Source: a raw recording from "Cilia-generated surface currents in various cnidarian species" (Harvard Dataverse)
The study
The authors filmed live cnidarians of many groups, usually three specimens or colonies per species, after applying a concentrated suspension of fluorescent beads to trace any water movement along the body surface. No treatments or controls are recorded.

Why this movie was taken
It is one recording in that raw survey, not chosen for what it shows. Ricordea is a corallimorpharian: a flat polyp whose oral disc bears short berry-like tentacles. It is a magnified colour video under red fluorescence lighting. Beads (63-75 µm) are bright dots, clumps or clouds, or discs when out of focus; glow enlarges them. Cilia are not labelled and no tissue stain is recorded; tints depend on lighting. The animal's orientation, the bead application time and µm/pixel are unknown. The black curved border is the edge of the optics. One frame in 4 is kept: 247 frames, 0.1335 s apart, 0.0 to 32.8 s of a 33 s video, dark margins cropped. Beads can also move by sinking, leftover flow or the animal's own movement, and can stick in mucus; whole-view shifts and focus or brightness changes can come from the camera or operator.

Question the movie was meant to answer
Do beads move along the surface of this polyp, and if so where, in which direction and how fast?

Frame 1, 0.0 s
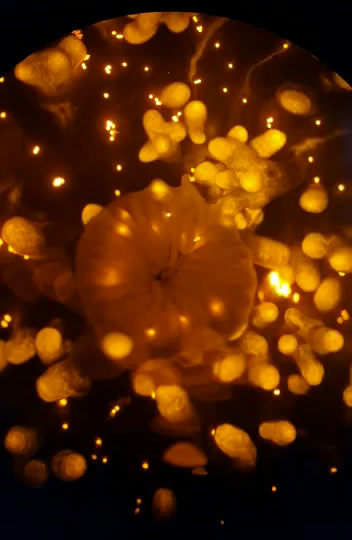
We are looking at the oral face of a Ricordea polyp, a flat sheet of two epithelia around a thin mesoglea, with short, rounded tentacles rising from the disc. The large central dome, creased by radial folds that converge on a small dark slit, is most likely the oral cone around a nearly closed mouth. The folds probably reflect the pharynx and the internal mesenteries, whose muscles can pull the mouth open. Tentacles and disc glow without any recorded stain, probably from the animal's own fluorescent proteins, perhaps with some light from symbiotic algae.

In many other anthozoans, ciliated epidermal cells drive water and mucus over the surface, carrying food to the mouth or clearing sediment. The beads test whether this polyp does so: sustained, directed travel along tissue would suggest ciliary transport, whereas sinking, residual flow, mucus trapping or muscular movement could mimic or mask it.

At this moment the polyp is expanded, with its tentacles plump and the mouth almost shut. Beads lie singly and in small groups on the disc between tentacles, with one dense cluster among the tentacles beside the cone, possibly bound by mucus. Few obvious beads sit on the cone; its softer glows may be out-of-focus beads or tissue. A single frame cannot show whether anything is being transported.

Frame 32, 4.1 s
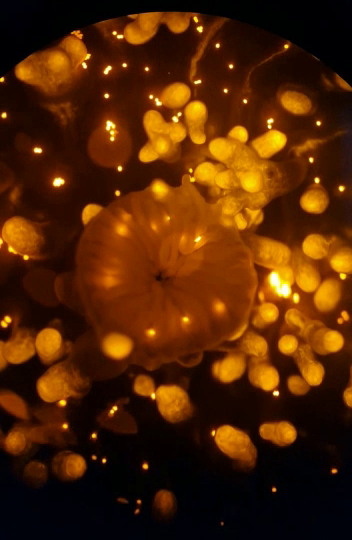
Water above the polyp is moving, while almost everything on its surface stays put. Out-of-focus beads, seen as broad translucent discs, are suspended well away from the tissue. A stream of them sweeps past one side of the oral cone, covering roughly a third of the cone's width each second, then thins out. They pass over tentacles and bare disc alike without visible deflection, while others nearer the cone drift the same general way more slowly. This is probably bulk or leftover flow, though cilia could contribute.

Sharp beads between the tentacles, and the dense cluster, hold their places, so any ciliary transport there is too weak to move them or mucus or adhesion is holding them. One exception creeps by about a bead's width relative to its neighbours, slightly toward the cone, which alone does not show feeding transport.

The cone keeps its shape with the mouth nearly closed, and its soft glows stay with it, favouring tissue or attached beads.

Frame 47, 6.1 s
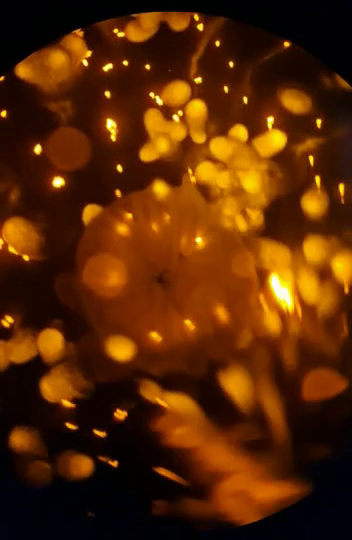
The water above the polyp keeps drifting while its surface holds still, and then an outside disturbance intervenes. One suspended, out-of-focus bead passes over the cone beside the mouth and travels to the cone's margin at roughly a quarter of the cone's width per second. Another, beyond the cone, drifts the same way more slowly. The first could suggest outward ciliary clearing, but its height above the tissue and their shared direction favour bulk flow. The mouth neither opens nor captures it. Sharp beads between tentacles stay in place until about 5.5 s.

From 5.6 s, tentacles and beads on one side of the disc smear together, and by 6.1 s the stretching reaches the dense cluster and more distant beads. Tissue and beads distorting together suggests refraction by a disturbed water surface rather than tentacle contraction. By 6.0-6.1 s a large blurred glowing mass has entered at the same edge of the disc, probably an object brought in by the operator. The cone keeps its outline, with no clear withdrawal, but bead displacements in the distorted area cannot be trusted for now.

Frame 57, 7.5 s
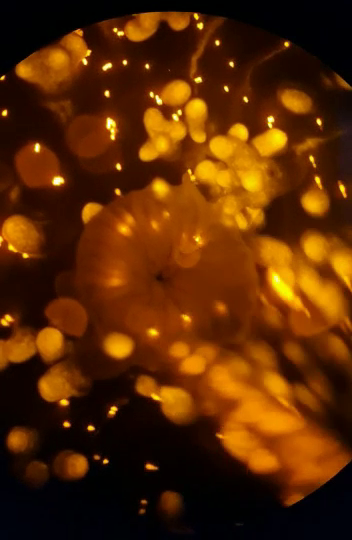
Suspended beads now show that water crosses the oral cone in one direction rather than flowing radially around the mouth. The bead followed earlier leaves the cone's margin, while a smaller, out-of-focus one on the opposite side moves inward toward the mouth at a similar speed, roughly a fifth of the cone's width per second. Others over the disc drift broadly the same way. Feeding or clearing cilia arranged around the mouth would be expected to move both inward or both outward, so bulk flow remains the better explanation at this height.

The glowing mass at the disc's edge moves as one tapered body, shifting back and forth, so it is probably a pipette loaded with beads. Tentacles beside it regain their rounded shapes by 6.8-7.2 s, then stretch again by 7.5 s, supporting refraction over contraction. Sharp beads far from it stay in place, and the mouth remains nearly closed.

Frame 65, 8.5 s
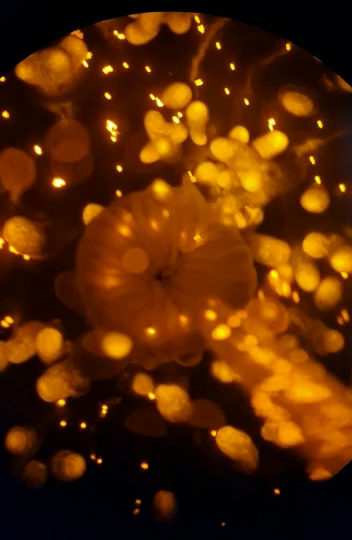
The bead approaching the mouth in the last note now gives a clear answer: the polyp neither draws it in nor turns it back. It passes just beside the mouth by about 8.0 s and carries on outward over the far half of the cone, covering nearly a third of the cone's width in one second. One nearly straight path that is first inward, then outward, fits water crossing above the cone, not mouth-centred ciliary transport. Out-of-focus beads beyond the cone drift broadly the same way, but more slowly.

The probable pipette sweeps along the cone's margin, its bright contents moving with it. Tentacles beside it regain rounded outlines at 7.6-7.9 s, again favouring refraction over contraction, and show no clear withdrawal despite its closeness. Sharp beads on the disc below the cone shift slightly sideways, but nearby tentacles partly shift too, so this may be residual distortion or stirring, not surface transport. New translucent discs near the tip may be freshly suspended beads, though release is not visible.

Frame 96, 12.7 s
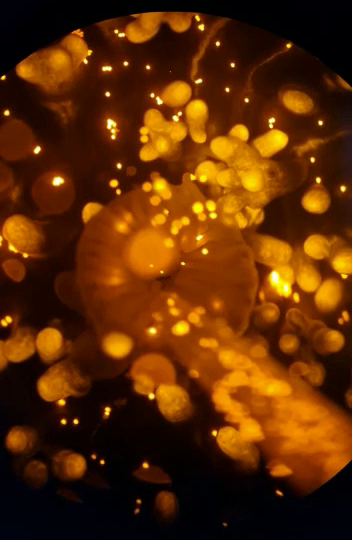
The polyp is now being dosed with beads near its mouth, so the fast outward movement belongs to a jet rather than its cilia. The pipette tip reaches over the cone, beads appear beyond it by 11.3 s, and some streak at 12.0 and 12.4 s. By 12.7 s most are scattered past the mouth, over the far half of the cone and onto nearby tentacles. One small, sharp bead left close to the mouth behaves differently: from 12.4 to 12.7 s it moves about two bead widths toward the slit, against the spread. That could be water drawn back behind the jet or a first hint of an inward current near the tissue.

The polyp keeps its mouth nearly closed and shows no clear tentacle withdrawal. Large suspended discs still drift the earlier way, one crossing the cone at about a fifth of its width per second, supporting bulk flow.

Most sharp disc beads stay put. One below the cone creeps about a bead and a half toward a stationary neighbour. It shares the sideways part of the drift overhead but none of its outward part, and a faint thread runs from a nearby clump, so mucus sliding over the epidermis may be carrying it.

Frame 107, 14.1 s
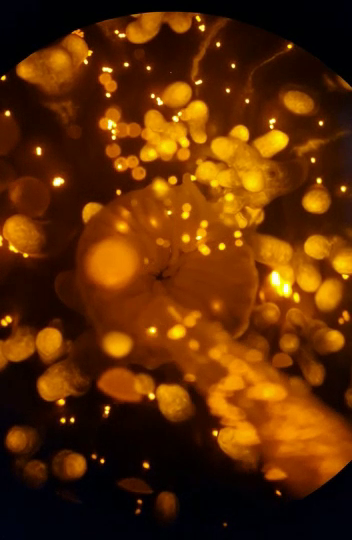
The polyp's mouth region is being flushed by repeated jets, which swamp any current of its own except perhaps in the pauses. The first batch leaves the far margin of the cone by about 13.3 s, going out of focus over the disc and tentacles and then drifting outward at roughly a fifth of the cone's width per second. A second batch emerges near the mouth from 13.2 s, streaks past it at 13.9 s, and has spread over the far half by 14.1 s. Fast travel near the tip followed by slow spreading fits a jet losing momentum.

In the pause before that second batch, sharp beads close to the mouth move the other way. One edges about a bead and a half toward the slit by 13.5 s, at roughly a fourteenth of the cone's width per second, and another, on the opposite side, also closes on it. Approach from two sides fits weak inflow at the mouth, though it is too brief to rule out recoil from the jet.

The large suspended disc crosses the cone in a different direction, so bulk drift still acts above. Most sharp beads between tentacles stay put, probably settled or held by mucus. The mouth remains nearly closed, with no evident capture, and the tentacles show no withdrawal.

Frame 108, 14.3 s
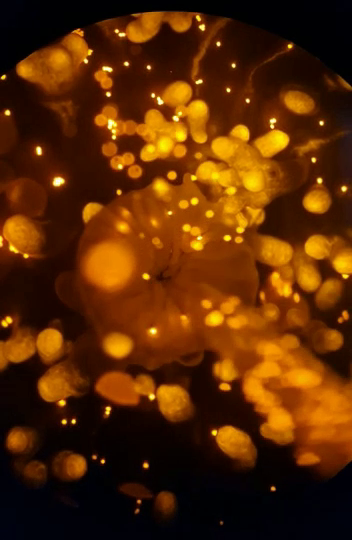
The operator begins pulling the pipette back from the polyp, and the beads it leaves behind are already slowing, as expected of a jet without a push behind it. Beads beyond the mouth no longer streak; most shift only slightly farther outward, at roughly a third of the cone's width per second, while the earlier batch creeps on over the disc. That is still too soon after ejection to credit cilia. One small bead on the far half of the cone holds its place while neighbours move past, so it may be stuck to the epidermis or its mucus, or sit in slower water close to the tissue.

The tentacle the pipette had partly covered reappears plump, while those beside the pipette's new position and the dense cluster look distorted or dimmed, again favouring optics over contraction. The mouth stays nearly closed, and the large suspended disc keeps its earlier drift, so the polyp shows no visible response.

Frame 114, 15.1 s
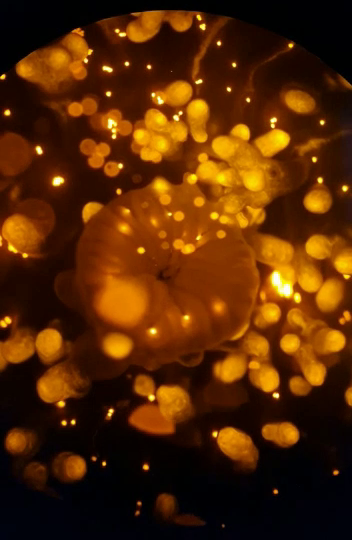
The polyp's oral cone is now free of the pipette, and the flow left over it is dying away rather than being sustained, which favours a fading jet over cilia. A bead beside the mouth moves away over the cone, its pace falling from about a third of the cone's width per second to under a tenth. Some beads farther out on the cone have nearly stopped, perhaps close to the tissue, where water moves slowest or mucus holds them. The earlier batch still spreads outward over the disc.

Higher water behaves differently: the large out-of-focus disc on the cone travels in roughly the opposite direction to that bead without slowing similarly, at about a quarter of the cone's width per second, so bulk flow persists above.

The tentacles beside the pipette's path reappear plump by 14.5-14.7 s, and the dense cluster sharpens in place as the pipette leaves, confirming that their dimming was optical. The mouth remains nearly closed. Any steady ciliary current should become easier to recognise as the jet fades.

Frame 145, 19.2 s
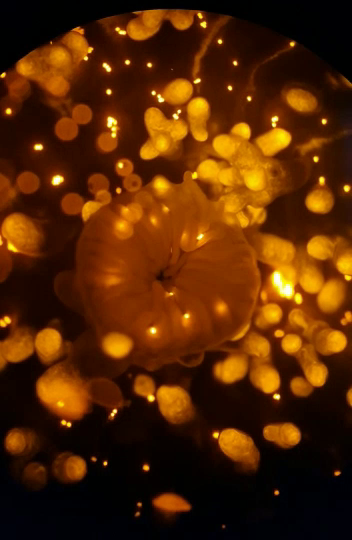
Water above the polyp keeps moving after the jet, and over most of the cone its cilia still leave no clear signature. Beads near the mouth cross the far half of the cone at a steady tenth or so of its width per second through to 19.2 s, so a sustained flow has taken over from the fading jet. Their paths first lead outward, then bend sideways across the radial folds, which fits bulk drift better than mouth-centred clearing. Their growing blur suggests they are lifting off the tissue, and those farther out travel faster. On the near side, the large disc leaves the cone and slows over a tentacle, so suspended beads diverge and an outward ciliary contribution cannot be excluded.

Close to the tissue there are weak signs of something else. A faint speck, dimmer than a bead, wanders at the slit from about 16.2 to 18.2 s. The creeping disc bead reaches its neighbour, having covered nearly a fifth of the cone's width in 19 s, although the drift overhead has swung from one sideways direction to the other. That persistence suggests slow transport in surface mucus.

A fold on the mouth's near side becomes more prominent, with a bright streak along its crest by about 18.5 s. Lip or mesentery muscles may be reshaping it, but the mouth has not opened clearly and nothing is seen swallowed.

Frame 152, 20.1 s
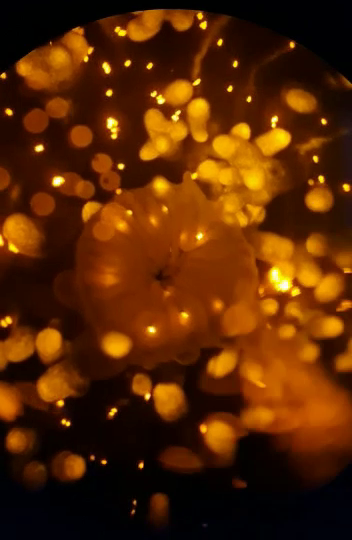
The water above the polyp is being pushed again from outside, which masks any slow ciliary current. From 19.7 s tentacles and beads beyond the cone's near margin deform together, before a large blurred mass, probably the bead-loaded pipette or a cloud from it, enters and reaches that margin by 20.1 s. The tentacles' stretched tips and the suspended beads' lens-like shapes fit refraction at a disturbed surface better than contraction.

Far from the mass, suspended discs stay almost still until 19.5 s, then lurch outward and slow again. The large disc over the tentacle picks up to about a third of the cone's width per second and leaves it, exposing an unaltered tentacle. Separate beads speeding up as the disturbance starts favours pushed water over steady ciliary beating. Sharp disc beads on the far side, beneath this moving water, hold their places, so the motion scarcely reaches the tissue or mucus and adhesion resists it.

The mouth stays nearly closed, and the bright streak on its near fold dims in place, so swallowing is unsupported.

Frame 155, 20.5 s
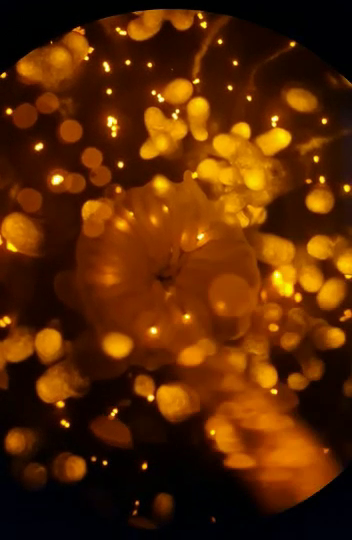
The operator's probable pipette is stirring the water again, and the suspended beads respond together while the polyp's surface hardly does. Over the far disc, the group of out-of-focus beads shifts outward almost as a unit, away from the disturbance, at about a sixth of the cone's width per second. Sharp beads beneath them stay put, so this is pushed bulk water that barely reaches the epidermis, not surface transport.

The blurred mass draws back by 20.3-20.4 s and returns at 20.5 s as a tapered body reaching toward the cone, which favours a pipette over a loose cloud. As it draws back, nearby tentacles look rounder and a streaked bead beside one becomes a compact dot, again fitting optical distortion.

A large disc, probably a suspended bead, lies over the cone's near half at 20.5 s, but its path is untraceable, so it is not evidence of feeding flow. The mouth and nearby cone surface shift slightly, as do adjacent tentacles, so muscular opening is not shown.

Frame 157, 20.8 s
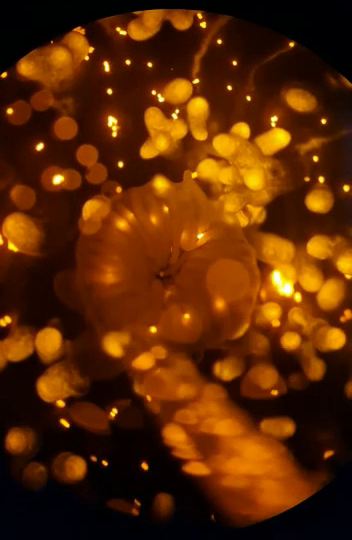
The operator's pipette is driving the fastest water movement here, and the polyp's cilia contribute nothing that can be separated from it. As the pipette sweeps sideways along the cone's near margin, lens-shaped suspended beads just ahead of it travel about half the cone's width per second. The group over the far disc moves outward only about a quarter as fast. Speed falling with distance from the moving object fits displaced water, though a slower background flow could also carry the far group. Sharp beads on the disc beneath these drifters barely shift.

The large disc on the cone is now traceable: it moves steadily past one side of the mouth at nearly a third of the cone's width per second, away from the pipette's side of the cone. It slides off a bright spot that stays with the cone, so it is suspended above the tissue. The polyp neither captures it nor visibly opens its mouth.

Tentacles uncovered behind the pipette are plump, and the dense cluster sharpens in place, so there is still no sign of withdrawal.

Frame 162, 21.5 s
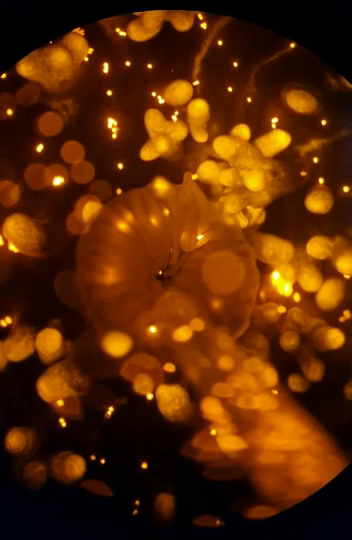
A bead comes into view at the polyp's mouth without being seen to arrive across the cone. It appears inside the slit at 20.8 s as a dim, blurred disc, sharpens and brightens by about 21.2 s, and then shifts by about a bead's width along the slit's edge. It may have risen out of the pharynx, which would mean the mouth can release particles while nearly closed, or it may have sunk into the slit from the water above. No swallowing is shown.

The water above moves at different rates in different places. The large suspended bead over the cone, which had been crossing at nearly a third of the cone's width per second, almost stops after 20.9 s. Over the far disc, the group of out-of-focus beads keeps drifting outward at about an eighth of the cone's width per second, even while the pipette pauses from about 20.9 to 21.2 s, so momentum or a slower bulk flow probably sustains it. Outward clearing by cilia could add to it, but sharp beads on the disc below still hold their places.

As the pipette sweeps on, a tentacle behind it reappears plump, showing no contraction from its passage.

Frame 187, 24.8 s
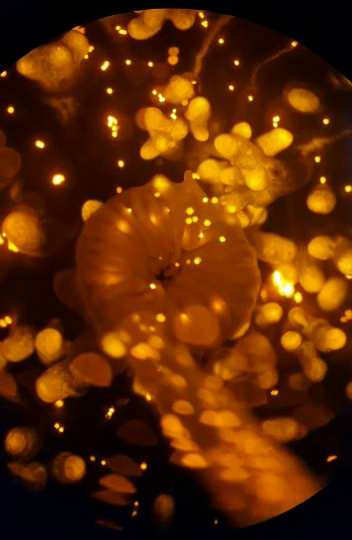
The polyp's mouth is being dosed again, so fast flow across the cone is the operator's jet, but between pulses a few beads move back toward the mouth. Beads streak past the mouth from about 21.9 s and in a stronger fan at 23.2 s. By 23.7 s that batch has largely cleared the cone and is defocusing over the tentacles beyond, where it slows. From 23.4 to 24.0 s, two small sharp beads left in the crease beside the mouth slide inward by about two bead widths, at roughly a seventh of the cone's width per second, and wait at the slit's edge until a second pulse at about 24.3 s. They move against the jet, so either water is drawn back as the jet stops or cilia at the mouth pull in a thin layer. At 24.8 s new sharp beads lie scattered over the far half, too recently arrived to report ciliary transport.

Higher water keeps its own pace. The large suspended bead has turned back toward the cone's near margin at about a tenth of the cone's width per second, perhaps in a return current. The group over the far disc drifts steadily outward and mostly leaves view, exposing sharp beads still fixed on the disc.

Tentacles in the jet's path stay plump and the mouth nearly closed. The bead at the slit leaves as the first streaks pass, probably flushed into the crease; swallowing is not shown.

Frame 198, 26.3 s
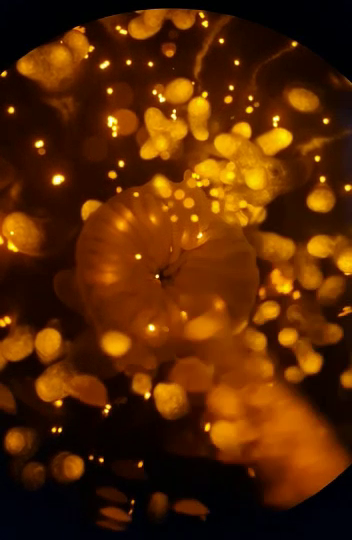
The operator gives the polyp another bead pulse and then lifts the pipette away, so fast flow over the cone still reports the jet. Beads streak across the cone at 25.3 s, a few more by 25.7-26.0 s, and by 26.3 s most lie near the far margin or over the tentacles beyond it, too recently ejected to reveal cilia.

One bead beside the mouth does not follow them. It slides slowly around the near lip, almost vanishes behind a small fold of the lip at about 26.0 s, and reappears at the slit's edge by 26.3 s. Being covered by tissue places it low against the lip, where the jet overhead hardly reaches. Its curved path from outer lip to slit could come from local ciliary flow, mucus or a sheltered eddy, and cannot yet be assigned. The mouth stays nearly closed.

Over the far disc, an out-of-focus bead drifts sideways at about a tenth of the cone's width per second through the pulse and withdrawal, sliding over a sharp group that stays fixed. That separates moving upper water from still beads at the epidermis. Tentacles uncovered by the pipette are plump, with no sign of withdrawal.

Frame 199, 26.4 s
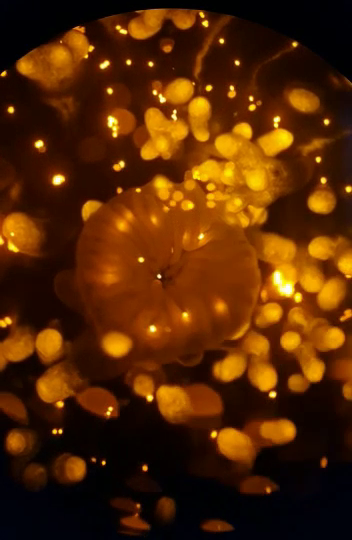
The polyp's near side is uncovered as the pipette leaves, and the flow there is probably its wake, not ciliary transport. Large out-of-focus discs over the near disc, probably suspended beads, jump away from the cone in one frame, the clearest by nearly a tenth of the cone's width, while a neighbouring tentacle hardly moves. That is far faster than their earlier drift and follows the withdrawal. Sharp beads nearby shift less, along with some tentacle outlines, so much of their displacement may be recovering refraction.

Across the mouth, the last pulse crowds against the cone's far margin, still apparently moving outward. Water thus moves away from the cone on both sides, but for different mechanical reasons, and this should not be read as radial clearing.

The lip bead stays with the nearly closed mouth; its tiny shift is shared by the cone. Uncovered tentacles are plump and the dense cluster regains brightness in place, so no withdrawal or swallowing is seen.

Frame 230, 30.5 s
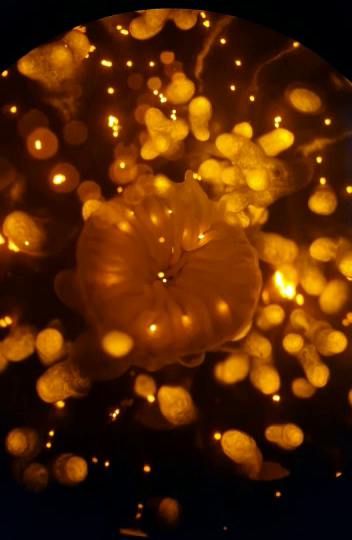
The polyp now shows beads converging on its mouth, the best evidence so far for surface transport. With the pipette gone, one sharp bead creeps inward over the far half of the cone at about a twentieth of its width per second and reaches the lip by about 29.2 s. Another waits at the far margin until about 27.6 s, then runs inward at nearly a quarter of the cone's width per second, covering almost 0.4 of that width before stopping just short of the slit at 29.2 s. Out-of-focus beads above it glide sideways at about a tenth, so bulk flow does not explain it. It then moves back outward at about a tenth, blurring as if rising off the tissue.

The earlier lip bead circulates instead of resting. It dips behind the near lip fold at about 27.1, 27.9, 28.8 and 30.1 s and re-emerges each time, in bursts faster than the drift overhead. Motion this regular seconds after withdrawal is hard to credit to a fading wake. Cilia drawing water in along the surface and returning it above is the simplest explanation; corals make such near-tissue vortices (PMC7200650), and black corals carry particles to the mouth this way (PMC13319206). The lip fold also shifts, so muscle may contribute. No swallowing is seen.

On the near side, suspended beads slow as they move outward, as expected of a dying wake, and most sharp disc beads stay fixed.

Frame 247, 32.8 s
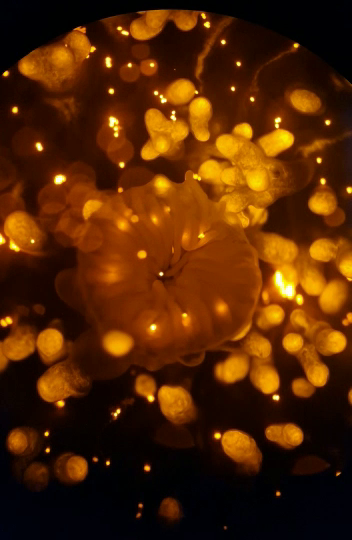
The polyp lets go of one of the two beads at its mouth, in a way that fits a small circulation rather than one-way feeding. From about 30.9 s that bead leaves the lip and moves outward over the far half of the cone at about a fifteenth of the cone's width per second, growing blurred as if it rises off the tissue. The bead that ran inward earlier travels ahead of it the same way. Both came in sharp, close to the surface, and go out blurred, above it, so water drawn in along the cone may turn upward at the mouth and leave overhead. Bulk flow picking them up, or cilia clearing rejected particles, could also explain the outward leg.

The remaining lip bead keeps circulating: it swings to the other end of the lip by about 31.5 s, slips behind the lip fold at 32.2-32.3 s, and is back at the slit by 32.4-32.8 s. The nearly closed mouth holds it without swallowing it.

On the far disc, a bead pair pivots almost in place beneath faster suspended beads, and on the near disc another pair slowly separates, so weak shear or cilia act there, while most sharp beads hold still. The movie therefore ends with a local current at the mouth, probably ciliary, that outlasts the pipette by six seconds, but no general transport across the disc.

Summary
The Ricordea polyp stayed expanded for all 32.8 s. Its tentacles remained plump and the mouth on its folded oral cone nearly closed. Until about 8.5 s, suspended beads crossed the cone in one direction, passing beside the mouth without being drawn in or turned back, while most beads on the disc stayed put, probably settled or held by mucus. From about 11.3 to 14.1 s, and again from about 21.9 to 26.3 s, a probable pipette ejected beads beside the mouth, and the jets spread outward and slowed. In pauses between pulses (12.4-13.5 s and 23.4-24.0 s), a few sharp beads close to the mouth edged inward to the slit. After the pipette left at 26.3 s this became clearer. Two beads travelled inward over the cone, reaching or nearly reaching the lip at about 29.2 s, then moved outward while blurring, and a third circled at the lip to the end, repeatedly passing behind a fold. I saw no swallowing or tentacle withdrawal. Most movement fits bulk water and jets, but the circulation at the mouth is probably ciliary.

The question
The movie answers this partly. Beads do move along the surface near the mouth: inward over the cone at about 0.05 and 0.24 cone widths per second (26.4-29.2 s), against or across the drift overhead, which ran at about 0.1. Outward movement followed at about 0.07-0.1, apparently higher above the tissue. Another recording of this species in the same survey, with no pipette in view, shows the same pattern of sharp beads running in to the mouth and leaving it blurred, which makes jet recoil a weaker explanation. Away from the mouth, one disc bead crept about 0.01 cone widths per second from 0.0 to 19.2 s, perhaps in mucus, but most stayed fixed; small outward shifts shared by beads and tentacles probably come from the view, the water level or slight expansion. Drift over the cone before dosing (about 0.2-0.3 cone widths per second at 6.1-8.5 s) and fast flow during dosing were not ciliary. Cilia were not imaged, and without a scale absolute speeds are unknown.

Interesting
First, a bead circled at the nearly closed mouth about once a second without being swallowed. Cilia drawing water in along the cone and returning it above would do this, as ciliary vortices do over corals (PMC7200650), and black-coral cilia carry particles to the mouth and sometimes eject them (PMC13319206). Lip movement or a sheltered eddy could contribute. I am fairly confident of the circulation, less of its cause. Side-view tracking of small tracers in still water, with and without a reversible ciliary inhibitor, could separate these.

Second, the polyp showed no visible withdrawal or swallowing in response to repeated jets. It may ignore inert particles lacking food chemicals, be habituated, or respond too slowly for this recording. I am fairly confident in the lack of response, but not the reason. Longer trials comparing plain water, beads, food extract and extract-coated beads would test it.

Third, the tentacles glow more brightly than the oral cone throughout. They may contain more fluorescent protein or symbiotic algae, although thickness, focus and lighting could contribute. The contrast is clear; a molecular difference is only a guess. Spectral confocal imaging of bead-free polyps, with algal counts and protein-gene expression, could test it.

